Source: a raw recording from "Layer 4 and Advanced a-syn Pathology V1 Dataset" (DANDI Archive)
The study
Alpha-synuclein preformed fibrils, which seed Lewy-like aggregates, were injected into mouse primary visual cortex (V1), and neuronal calcium was imaged there in living mice months later. The collection was made to follow activity in layer 4 (3-6 months after injection) and, in other mice, at an advanced stage.

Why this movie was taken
It is a visual stimulation run (labelled DG, read as drifting gratings) in Scnn1a-Cre:GCaMP8s mouse 1965, 6 months after injection. Whether this mouse got fibrils or was a control is not stated, and stimulus times are not stored. Two-photon imaging of GCaMP8s, targeted mainly to layer 4 excitatory neurons; it brightens when they fire and does not label aggregates. Left: fluorescence, fixed contrast. Right: same field, rise above each pixel's 30th percentile in this clip, 0% (black) to +123% (white); fine speckle is noise, embossed edges are tissue motion. The clip is 59.6 s, 150 frames, about 0.4 s apart, each averaging 4 raw frames (10 per second), so fast events are blurred. Frames were rigidly aligned (up to 3 px) and smoothed; bleaching was not corrected. No scale; the picture may be rotated or mirrored.

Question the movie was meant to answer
Which cells in this field change in calcium signal during the run, when, and do they change together or separately?

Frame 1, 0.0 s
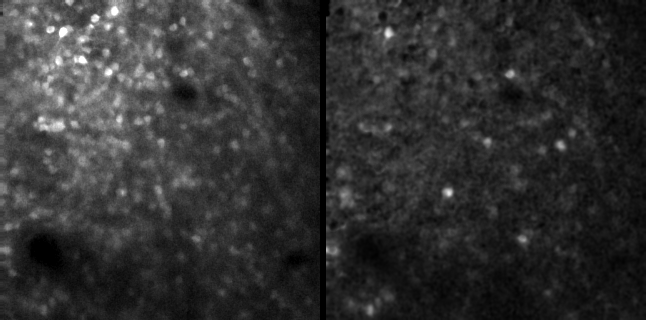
These are probably mostly layer 4 excitatory neurons of mouse V1, the main cortical recipients of visual input from the thalamus. When such a cell fires, calcium enters through voltage-gated channels and binds GCaMP8s, which brightens; pumps and buffers then clear the calcium and the signal decays. In mouse V1, neighbouring cells often prefer different grating orientations, so a drifting grating normally recruits a scattered subset rather than a patch. The run probes how these cells respond; in other work, alpha-synuclein aggregates disturb synapses and firing, but this animal's treatment is unknown.

The population starts sparsely active. About half a dozen well-separated somata stand clearly above their own baselines, including one bright cell in the densely labelled region and others beside a dark vessel-like gap and in dimmer tissue, while weaker rises appear in a short row of cells and near the field edge. Most of the brightest somata show little rise, so their resting brightness probably reflects expression, focus or sustained calcium rather than a current transient. The round dark gaps are probably blood vessels, which exclude the sensor. Because the clip opens with these cells already elevated, their onsets, and any link to a grating, cannot be judged yet.

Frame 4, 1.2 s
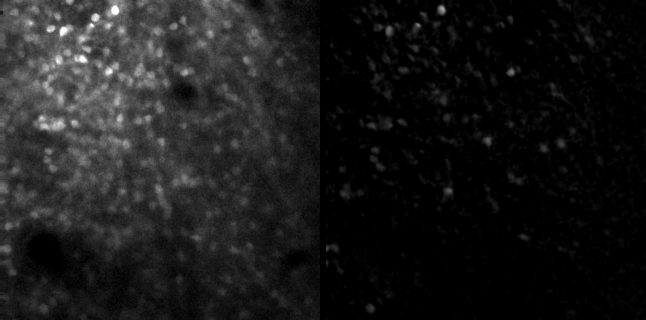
The opening activity subsides over this second while a few other cells join, so the active set is turning over rather than rising and falling as one. The cell below mid-field and the bright cell in the dense region lose much of their rise, as expected when firing slows and calcium is pumped out of the cytoplasm. Meanwhile three adjoining somata below the short row brighten by 0.8 s, as does a cell at the edge of the dense region, and both are still up at 1.2 s. The cell beside the vessel outlasts most, still about 40% above baseline, probably through continued firing, whereas the row falls below about 15%.

The diffuse signal between somata also falls, first in the dimmer tissue, then nearly everywhere by 1.2 s, a loss of about a fifth of its brightness. Declining activity in dendrites and axons would do this. Slanted edges among the dense cells show the tissue slid sideways at 1.2 s, which smears somata and may exaggerate some somatic declines, but sideways movement alone cannot dim the whole field. Without stimulus times, a grating's end cannot be inferred.

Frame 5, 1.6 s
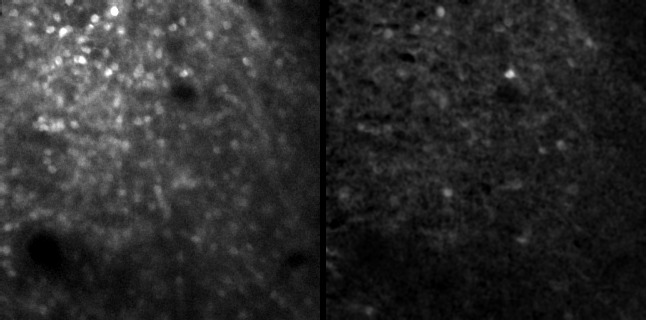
The cell beside the vessel strengthens its calcium signal while several others decline, so somata are still changing separately. Its rise roughly doubles back to its 0.4 s level by 1.6 s, probably from renewed spiking, although the background around it climbs too. The mid-field cell that was clear at 1.2 s sinks almost into that background, and the three adjoining somata below the short row no longer stand out; the close pair in the dimmer tissue stays modest, and the isolated cell below mid-field holds.

Against this turnover, the diffuse signal between somata rises across most of the field within one 0.4 s step, reversing its earlier dip, while the vessel beside the brightening cell stays dark. Synchronous calcium in dendrites and axons, from a stimulus or an arousal change, is the simplest explanation. Dark crescents and streaks beside bright somata show renewed sideways motion, which distorts cell outlines but would not brighten the tissue as a whole. A visual response still cannot be claimed without stimulus times.

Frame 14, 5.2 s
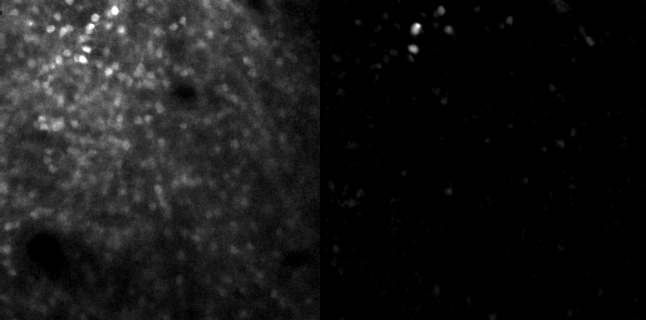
Two neighbouring neurons in the densely labelled region enter a strong, sustained calcium rise, the clearest activation so far. The upper one, which already had a smaller rise near 0.8 s, jumps by 2.0 s; the lower is only half-way up then and matches it by 2.4 s. Both remain high through 4.8 s, and the lower dims clearly by 5.2 s. Holding this long probably needs repeated spiking rather than one brief burst. Their near-shared onset could reflect common input or local coupling, but 0.4 s averaging cannot show the order of their first spikes. A nearby third cell rises less, as does a close pair between them and the vessel, which fades sooner. The vessel-side cell declines from 2.0 s and is almost at baseline by 5.2 s, so its timing is separate.

The diffuse signal stays variable until 4.0 s, then collapses, first in the dimmer tissue and almost everywhere by 5.2 s. Cell outlines stay as sharp as before, so a loss of focus is unlikely; reduced dendritic and axonal activity is the likelier cause. Both neurons dim with it but remain far above baseline.

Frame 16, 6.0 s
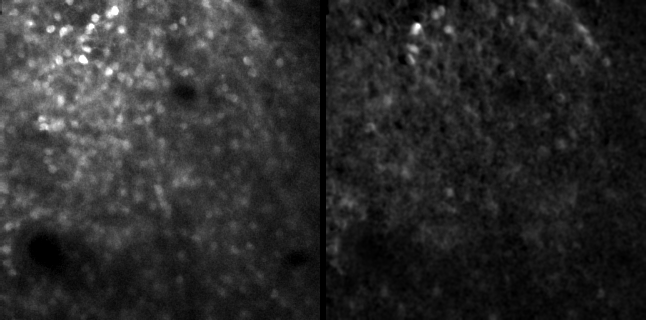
The two co-active neurons in the dense region stay above the quiet tissue around them through 5.6 s, so their sustained activity is separate from the diffuse signal. The upper cell remains strong, while the lower falls to less than half its earlier peak by 5.6 s and partly recovers by 6.0 s. A third soma just below them climbs steeply in the last step, to more than twice the rise of the tissue around it. Bright and dark crescents there make its shape unreliable, but it is probably beginning to fire. Two other somata, at the left of the dense region and at mid-height, also edge above their surroundings.

The diffuse signal jumps across nearly the whole field in this last 0.4 s step. Because cells are no sharper than before, the return probably reflects calcium in many dendrites and axons at once rather than a changed focal plane. A visual stimulus or arousal could drive it; these frames cannot separate the two.

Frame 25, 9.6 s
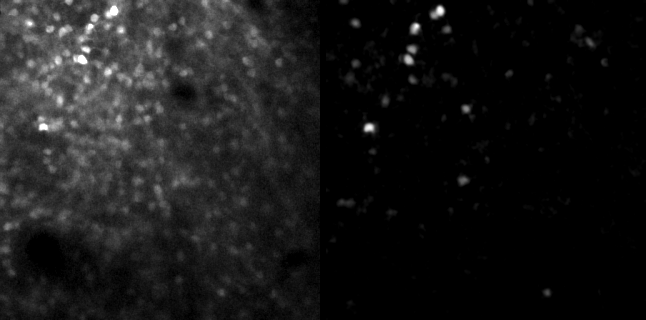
A scattered set of neurons switches on within about two seconds, the broadest recruitment so far, as expected if a grating drove only the cells tuned to it, though without stimulus times this is a guess. Many start close together but end separately. The cell at the left of the dense region is already strong at 6.4 s, near its maximum from 6.8 s and still high at 9.6 s, probably through repeated spiking. A cell between mid-field and the central vessel peaks around 8.0-8.4 s and then fades; the one beside that vessel fades from 6.8 s, and the one just above it drops quickly after 8.0 s. Two others, one below mid-field and one isolated in the dimmer tissue, join only from about 8.0-8.8 s. The soma below the two co-active neurons stays round and bright through 9.6 s, so it is firing as well.

The diffuse signal is high from 6.4 s and collapses by 9.6 s while many somata stay elevated, so their activity is distinct from it. Less dendritic and axonal activity probably explains the drop, because the cells remain sharply defined.

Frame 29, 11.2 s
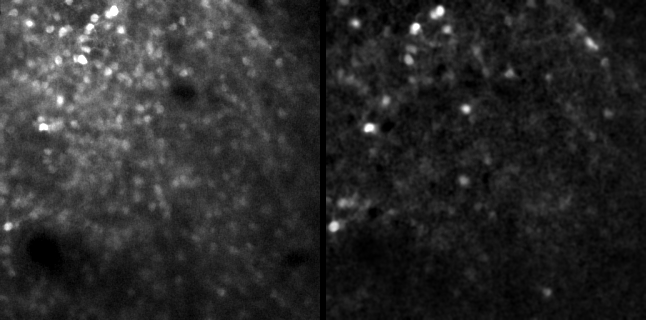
Most of the recruited neurons keep their calcium high, and one newcomer joins them, so individual cells still follow separate time courses. The cell at the left of the dense region stays bright throughout, probably through continued spiking, while a soma farther toward the central vessel at mid-height strengthens by 10.4 s and holds. Two neighbouring cells higher in the dense region stay nearly level as the tissue around them brightens, so their own firing is probably not increasing. The clearest onset is a soma beside the large lower vessel: it climbs from about 36% at 10.4 s to 100% by 11.2 s, as expected from a spike burst.

The diffuse signal recovers mainly between 10.0 and 10.4 s. Cells are equally sharp before and after, so renewed dendritic and axonal activity is the likelier cause. Dark spots beside some active cells are probably quiet neighbours that do not share this rise. An elongated structure near the field's edge more than doubles its rise, far more than the tissue around it, so it is probably an independently active cell or process.

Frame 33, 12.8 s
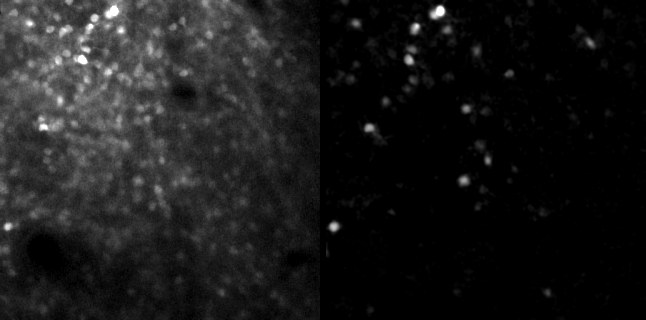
Individual neurons keep diverging while the shared signal around them collapses. The cell below mid-field climbs from 11.2 to 12.4 s, and a neighbour toward the central vessel emerges at 11.6-12.0 s and is still up at 12.8 s. Both rise against a falling background, so renewed spiking is the likelier cause. A soma in the dense region, below the upper bright cells, also strengthens slightly. In contrast, the cell beside the large vessel peaks at 11.6-12.0 s and then declines gradually, as expected when firing slows and calcium is cleared; the cell at the left of the dense region loses about two fifths of its rise.

The diffuse signal falls from 11.6 s to near baseline almost everywhere by 12.8 s. Cells stay sharply defined through the drop, so waning dendritic and axonal activity is likelier than a focus shift. The elongated structure at the field edge is still strongly up at 12.8 s, when the tissue between cells has gone quiet, which favours an independently active cell or process over background.

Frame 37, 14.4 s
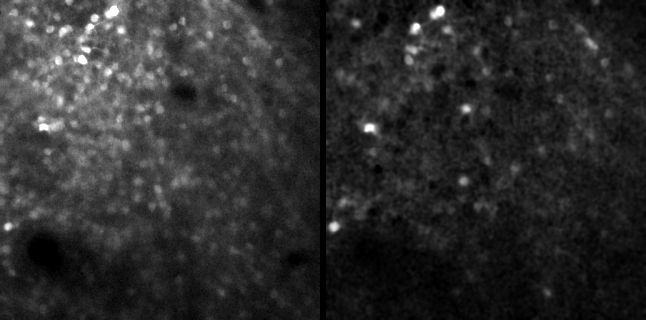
The same scattered neurons stay active while the shared signal swings down and back, so this interval shows little new recruitment. At 13.2-13.6 s nearly every soma dims together, by about a fifth, and the tissue between them drops by slightly more. Such a uniform step is hard to explain by separate cells all stopping firing. Cells remain sharp, so a focus shift is unlikely; a loss of synchronous input to neuropil, or a brightness change common to the whole image, fits better. The dips so far, near 1.2, 5.2, 9.6 and 13.4 s, come about every 4 s, as a repeating stimulus cycle could produce, although its timing is not recorded.

The diffuse signal returns from 14.0 s.

Cells that depart from this common swing say more. The cell at the left of the dense region rebounds beyond its 12.8 s level, and the mid-height soma brightens too, possibly through renewed spiking. The cell below mid-field recovers only to about its 12.8 s level despite the rising background, and its neighbour almost merges with it, as expected if their calcium is clearing. In the dense region, the upper cell of the lower close pair strengthens markedly, while the one below it lags.

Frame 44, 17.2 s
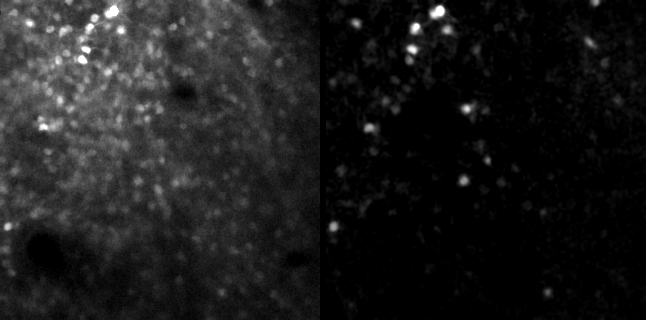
The neurons separate again under a falling shared signal. The cell at the left of the dense region stays bright through 15.6 s, then drops to a little over half that by 17.2 s, and the cell beside the large vessel declines as well; because the background falls alongside, part of both declines is probably shared rather than slower firing of their own. In contrast, the upper soma of the close pair below the brightest dense-region cells is near its maximum by 15.2 s and holds against the falling background, probably through repeated spiking. The cell below mid-field strengthens modestly and persists, while a small cell between it and the central vessel peaks at 15.6 s, then weakens. The mid-height soma gives the clearest individual event: it dips to half its peak at 16.4 s and rebounds strongly by 17.2 s while everything around it dims, which suggests renewed firing.

The diffuse signal falls progressively after 15.6 s to baseline at 17.2 s. Cells stay sharp throughout, so waning dendritic and axonal activity is more plausible than a focus shift. The fall again comes about 4 s after the previous one.

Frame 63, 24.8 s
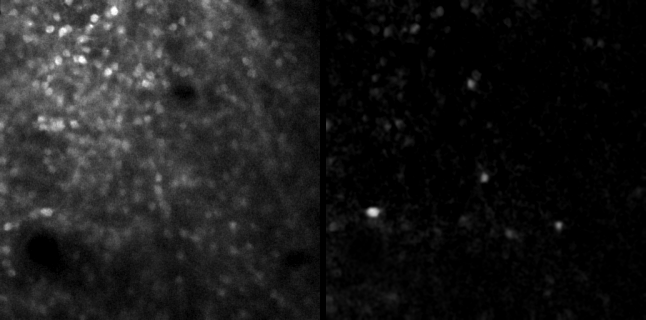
The long-active group hands over to a small, different set of neurons. Its cells dim together at 17.6-18.4 s and recover by 19.6 s along with the diffuse signal, the same shared swing as before, and the cell at the left of the dense region is bright again at 19.6 s. Between 20.8 and 22.4 s most of the group falls and stays low through 24.8 s, as expected when firing stops and calcium is cleared; one upper dense-region cell lasts longer, fading over the next two seconds.

Smeared somata and dark crescents at 20.8-21.2 s show real movement, but cells are nearly sharp again by 22.4 s and the pattern of unchanging structure is preserved, so a lasting change of plane is unlikely to explain the loss. Separate onsets argue for real turnover: a soma near the central vessel peaks at 23.2 s and another on the thin process below mid-field at 23.6 s, and both are dimmer by 24.8 s. A soma bordering the large vessel switches on strongly after 23.6 s while those two decline, probably through a spike burst. A new grating recruiting different cells is possible but untestable here.

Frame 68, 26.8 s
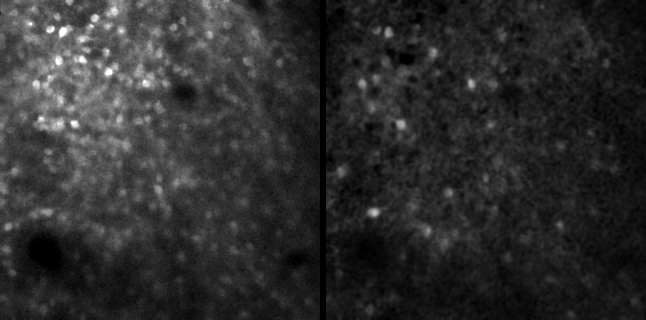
The neurons left active at 24.8 s wind down, and a different scattered set then switches on. By 25.6 s only four somata clearly exceed baseline: those by the large vessel, near the central vessel and on the thin process, plus an isolated cell in the dimmer tissue. All four are weaker than at 24.8 s, as expected when firing slows and calcium is cleared.

From 26.0 s a soma at the edge of the dense region and several higher up rise. The end cell of the short row climbs steadily to 26.8 s, outpacing its surroundings, so renewed spiking is likely. The somata by the central and large vessels both recover strongly, roughly doubling or more, the process soma sinks towards the background, and a cell below mid-field emerges only at 26.8 s. Staggered timing favours separate activity; a new grating is possible but untestable.

The diffuse signal vanishes, then returns from 26.0 s with cells equally sharp, so renewed dendritic and axonal input is likelier than a plane shift. A persistent dark patch among the dense cells is where the long-active neurons sat: now quiet, they do not share the rise around them.

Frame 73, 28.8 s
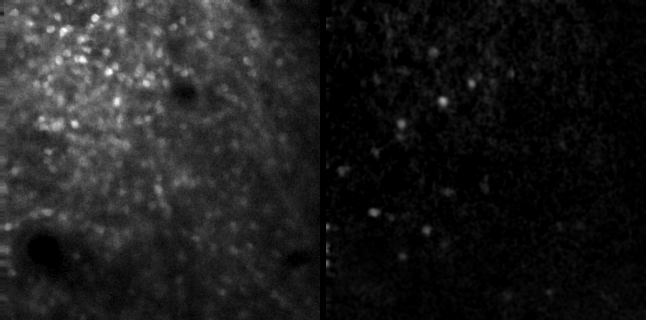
The neurons hand over again: several cells peak together and decay, then a neighbour switches on. The end cell of the short row, already climbing at 26.8 s, jumps to its peak at 27.2 s, stays bright at 27.6 s, and then fades stepwise to 28.8 s, as expected when a spike burst stops and calcium is cleared. An upper dense-region cell and one near the large vessel peak alongside it, then lose about two thirds of their rise.

A soma between the row and the cell near the central vessel is barely visible at 28.0 s but bright by 28.4 s. It outpaces a background that has just fallen, so new spiking is likelier than a shared swing. The soma bordering the large vessel loses about half its rise before steadying, while the somata at the left of the dense region are nearly lost by 28.4 s.

The diffuse signal peaks at 27.2 s and almost vanishes by 28.8 s. Dendritic and axonal activity may be waning, but jagged displacement at the field edge and smeared cells from 28.4 s show movement, which probably exaggerates the late dimming.

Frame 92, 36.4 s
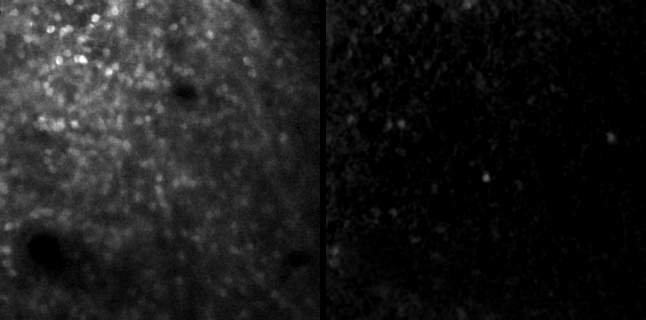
One neuron at the upper end of the slanted process at mid-field, the same cell that fired near 23.6 s, fires strongly again while the earlier active set winds down. It is modest at 30.0 s, the brightest cell by 31.2 s, and then decays through 34.0 s to a plateau that lasts to 36.4 s, as expected if a spike burst gives way to weaker firing. A glow along the process just below it at 31.2 s could be calcium in its own dendrite, or out-of-focus neuropil.

Other cells keep separate timing. The cell near the central vessel brightens at 30.0 s and then fades, while an adjoining soma peaks at 32.8 s; the large-vessel cell is nearly lost by 34.0 s. An isolated cell in the dimmer tissue emerges at 31.2 s and outlasts most others.

The diffuse signal favours the dimmer tissue at 31.2 s, then the dense region at 32.8 s, so it is not purely field-wide; local neuropil activity explains this more simply than focus. Nearly everything dims at 33.2-33.6 s and again around 35.2 s with cells still sharp. Movement smears cells at 29.6 s, and streaks at 36.4 s indicate a smaller shift.

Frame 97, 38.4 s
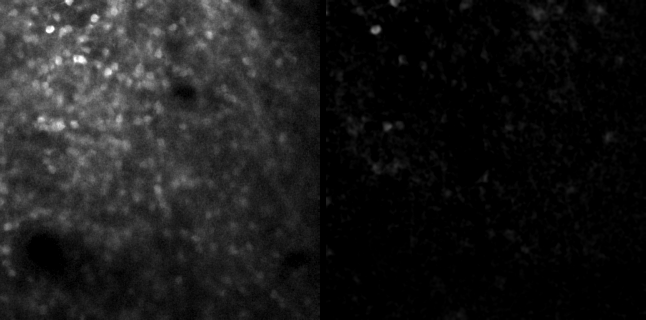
A neuron in the upper dense region switches on while the previously active cells finish winding down. It is barely above baseline at 37.2 and 37.6 s, then climbs to the strongest rise in the field by 38.4 s. Because much of this climb precedes the weak return of the surrounding signal, and neighbouring bright somata do not follow it, renewed spiking is likelier than a focus change. A cell at the nearby field edge also brightens late, though only part of it is visible.

The cell at the top of the slanted process loses its plateau and is almost gone by 38.4 s, and the isolated cell in the dimmer tissue fades too, as expected when firing stops and calcium is cleared. The last two somata of the short row stay modestly active, with the end cell weakening relative to its neighbour.

The diffuse signal is almost absent at 37.2 s, then returns first in the dimmer tissue and later below the row. That patchiness suggests local neuropil activity or tissue tilt; the faint group below the row cannot yet be separated from it.

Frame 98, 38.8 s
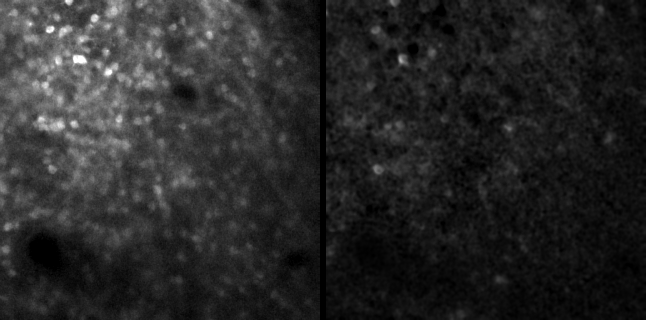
The neuropil and several neurons brighten together in this 0.4 s step, the diffuse signal returning across most of the field. Cells are no sharper or more blurred than before, so synchronous calcium in dendrites and axons is likelier than a shifted imaging plane. Several somata in the dense region now look dark, but their own fluorescence has not fallen: they include cells that fired early in the run and are quiet now, and they stand out because they share little of the rise around them. The dense-region soma between such spots, which was only weakly up a moment ago, more than triples its rise, so it is probably firing.

Another candidate for real recruitment is a soma below the short row. It stands out as a ring, as expected when GCaMP8s fills the cytoplasm but not the nucleus, and it lies within the faint group I could not separate from neuropil at 38.4 s. It also triples its rise, well beyond its surroundings, so spiking is plausible.

The upper dense-region cell dims slightly against the rising background, consistent with calcium clearance.

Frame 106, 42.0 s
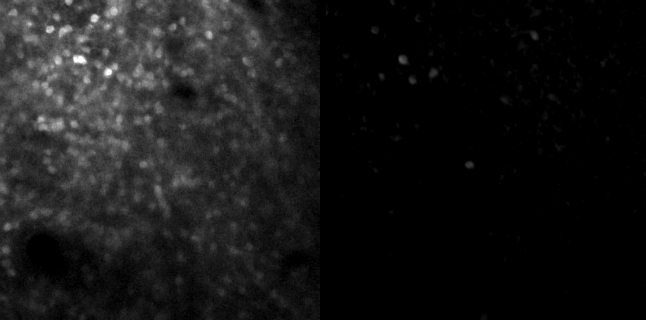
Two neurons fire separately, one after the other, while the shared signal comes and goes. The brightest dense-region soma stays up at 39.2 s, dips, climbs to a strong peak at 40.0-40.4 s as the surrounding signal falls, then decays to a modest level by 41.6 s. Its peak against a falling background makes renewed spiking likely. A mid-field cell above the slanted process is absent at 40.0 s, faint at 40.4 s and bright at 40.8 s, then dims. Nearby somata do not follow it, so a spike burst and subsequent calcium clearance are likely.

The ring-shaped soma below the short row holds until 39.6 s, then fades steadily and is almost lost by 41.2 s. Two neighbours below the brightest soma stand out by 41.6 s, while the dark spots vanish as the tissue between cells dims to match the quiet somata.

The diffuse signal partly returns at 40.8 s, mostly in the dense region, then collapses by 41.6 s. That local return points to neuropil activity, and the cells stay sharp through the collapse, so a focus shift is not needed to explain it.

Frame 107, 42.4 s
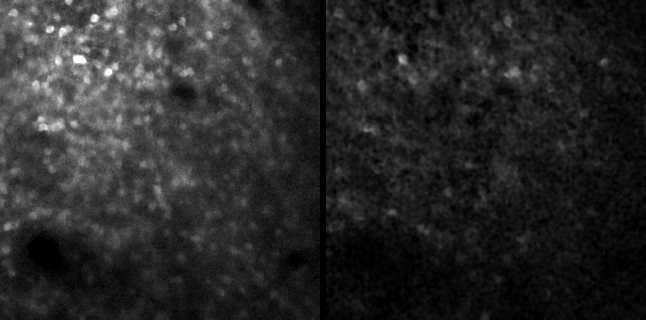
The neuropil brightens across the whole field in this 0.4 s step, and several neurons rise well beyond it. The diffuse signal returns from almost nothing with cells as sharp as before, so synchronous dendritic and axonal activity is likelier than a shift of the imaging plane. Dark spots reappear beside the brightest dense-region soma, as at 38.8 s, because quiet somata share little of the rise.

The soma just above the central vessel gives the clearest onset, going from near baseline to more than twice the rise of the surrounding tissue. The cell at the left of the dense region, long active in the first third of the run, also returns, although it shows mainly as a crescent, so its outline is uncertain. The brightest dense-region soma roughly doubles its rise, which suggests renewed firing.

Two cells run against this. The mid-field neuron above the slanted process sinks into the background, as does one of the two neighbours below the brightest soma, consistent with calcium clearance. Weaker rises in the dimmer tissue cannot be separated from the neuropil.

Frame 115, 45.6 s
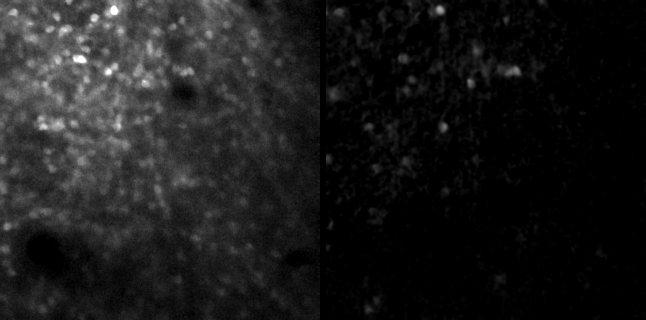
Several neurons sustain or begin firing as the shared signal dies away, so their activity separates from it. The cell just above the central vessel peaks around 43.2 s, stays high through 44.8 s, then drops to less than half by 45.6 s, as expected if repeated spiking slows and calcium is cleared. The cell at the left of the dense region peaks with it and, while its surroundings darken, declines gradually to about half by 44.4 s.

Onsets are staggered. A soma near the short row emerges at 44.4 s and is strong by 44.8 s. An upper dense-region cell surges at 44.8-45.2 s and is already weaker by 45.6 s, suggesting a brief burst. The brightest dense-region soma dips to 44.0 s and more than doubles at 44.4 s against a quiet background, so it probably fires again. The cell near the central vessel that was active from about 23 to 32 s reappears only at 45.6 s.

The diffuse signal falls sharply at 44.0 s with cells still sharp, so waning dendritic and axonal activity is the likelier cause. Movement smears the cells around 45.2 s.

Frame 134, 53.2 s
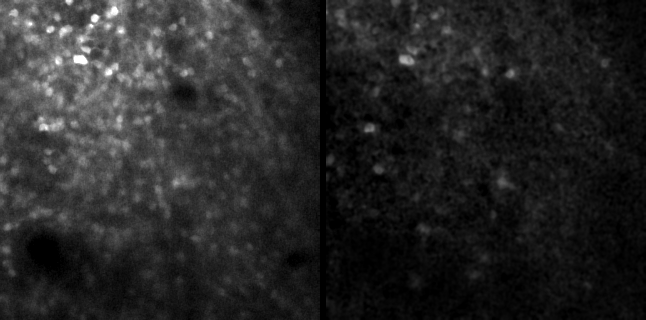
The active neurons fall nearly silent, then a different small set switches on in sequence. The soma near the short row and the cell near the central vessel peak at 46.0 s and fade; by 46.8 s the upper dense-region cell has weakened, and a few weak somata, including one in the dimmer tissue, appear briefly. At 49.2-49.6 s almost the whole field sinks, and only the cell just above the central vessel and one at the field edge faintly exceed baseline. Reduced firing and neuropil activity probably explain this; streaks at 48.0 s show sideways movement, but cells blur only slightly.

Recovery is staggered. An upper dense-region soma is up by 50.8 s, peaks strongly at 51.6 s before the field brightens, and no longer stands out at 53.2 s. The soma below the short row peaks at 51.6-52.4 s and then dims, so it probably fired separately. The brightest dense-region soma surges at 52.0 s, peaks at 52.4 s and is weaker by 53.2 s, as expected from a burst. The cell at the left of the dense region becomes bright only at 53.2 s, as does a mid-field soma with a glow beside it.

The diffuse signal returns first around the dense region, then more widely, suggesting local neuropil activity.

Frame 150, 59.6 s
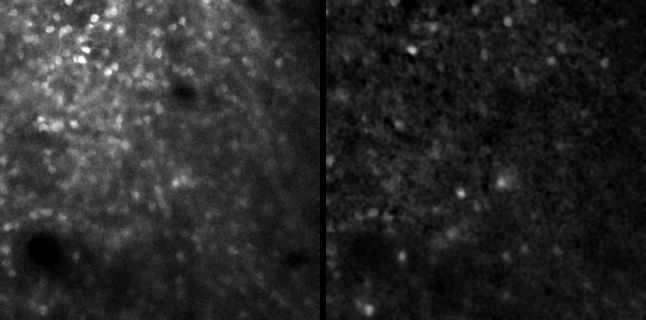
The neurons end the run as they began it, firing in a small, changing set. The soma bordering the large vessel is strongly up by 54.4 s and peaks at 56.4 s as the field around it goes dark, so sustained spiking is likely; it then fades as calcium is cleared. The mid-field soma peaks separately at 55.2-55.6 s, drops, and partly recovers by 59.6 s. A field-edge soma peaks at 56.8 s and stays elevated to the end.

A dense-region cell just above the brightest soma, the lower of the pair that rose together near 2.4 s, begins rising at 57.6 s, peaks at 58.0-58.4 s and is still well up at 59.6 s, so it probably keeps firing after an initial burst; the thin extension beside it could be its dendrite. A cell near the lower field edge holds from 57.6 s, while one near the slanted process climbs from about 58.4 s to a peak at 59.2 s.

The diffuse signal leaves the dense region first, lingers in the dimmer tissue at 54.4-55.2 s and is almost gone by 57.2 s before returning. That spatial pattern points to local neuropil activity rather than focus. Somatic activity is mostly separate, but no cell can be tied to a grating.

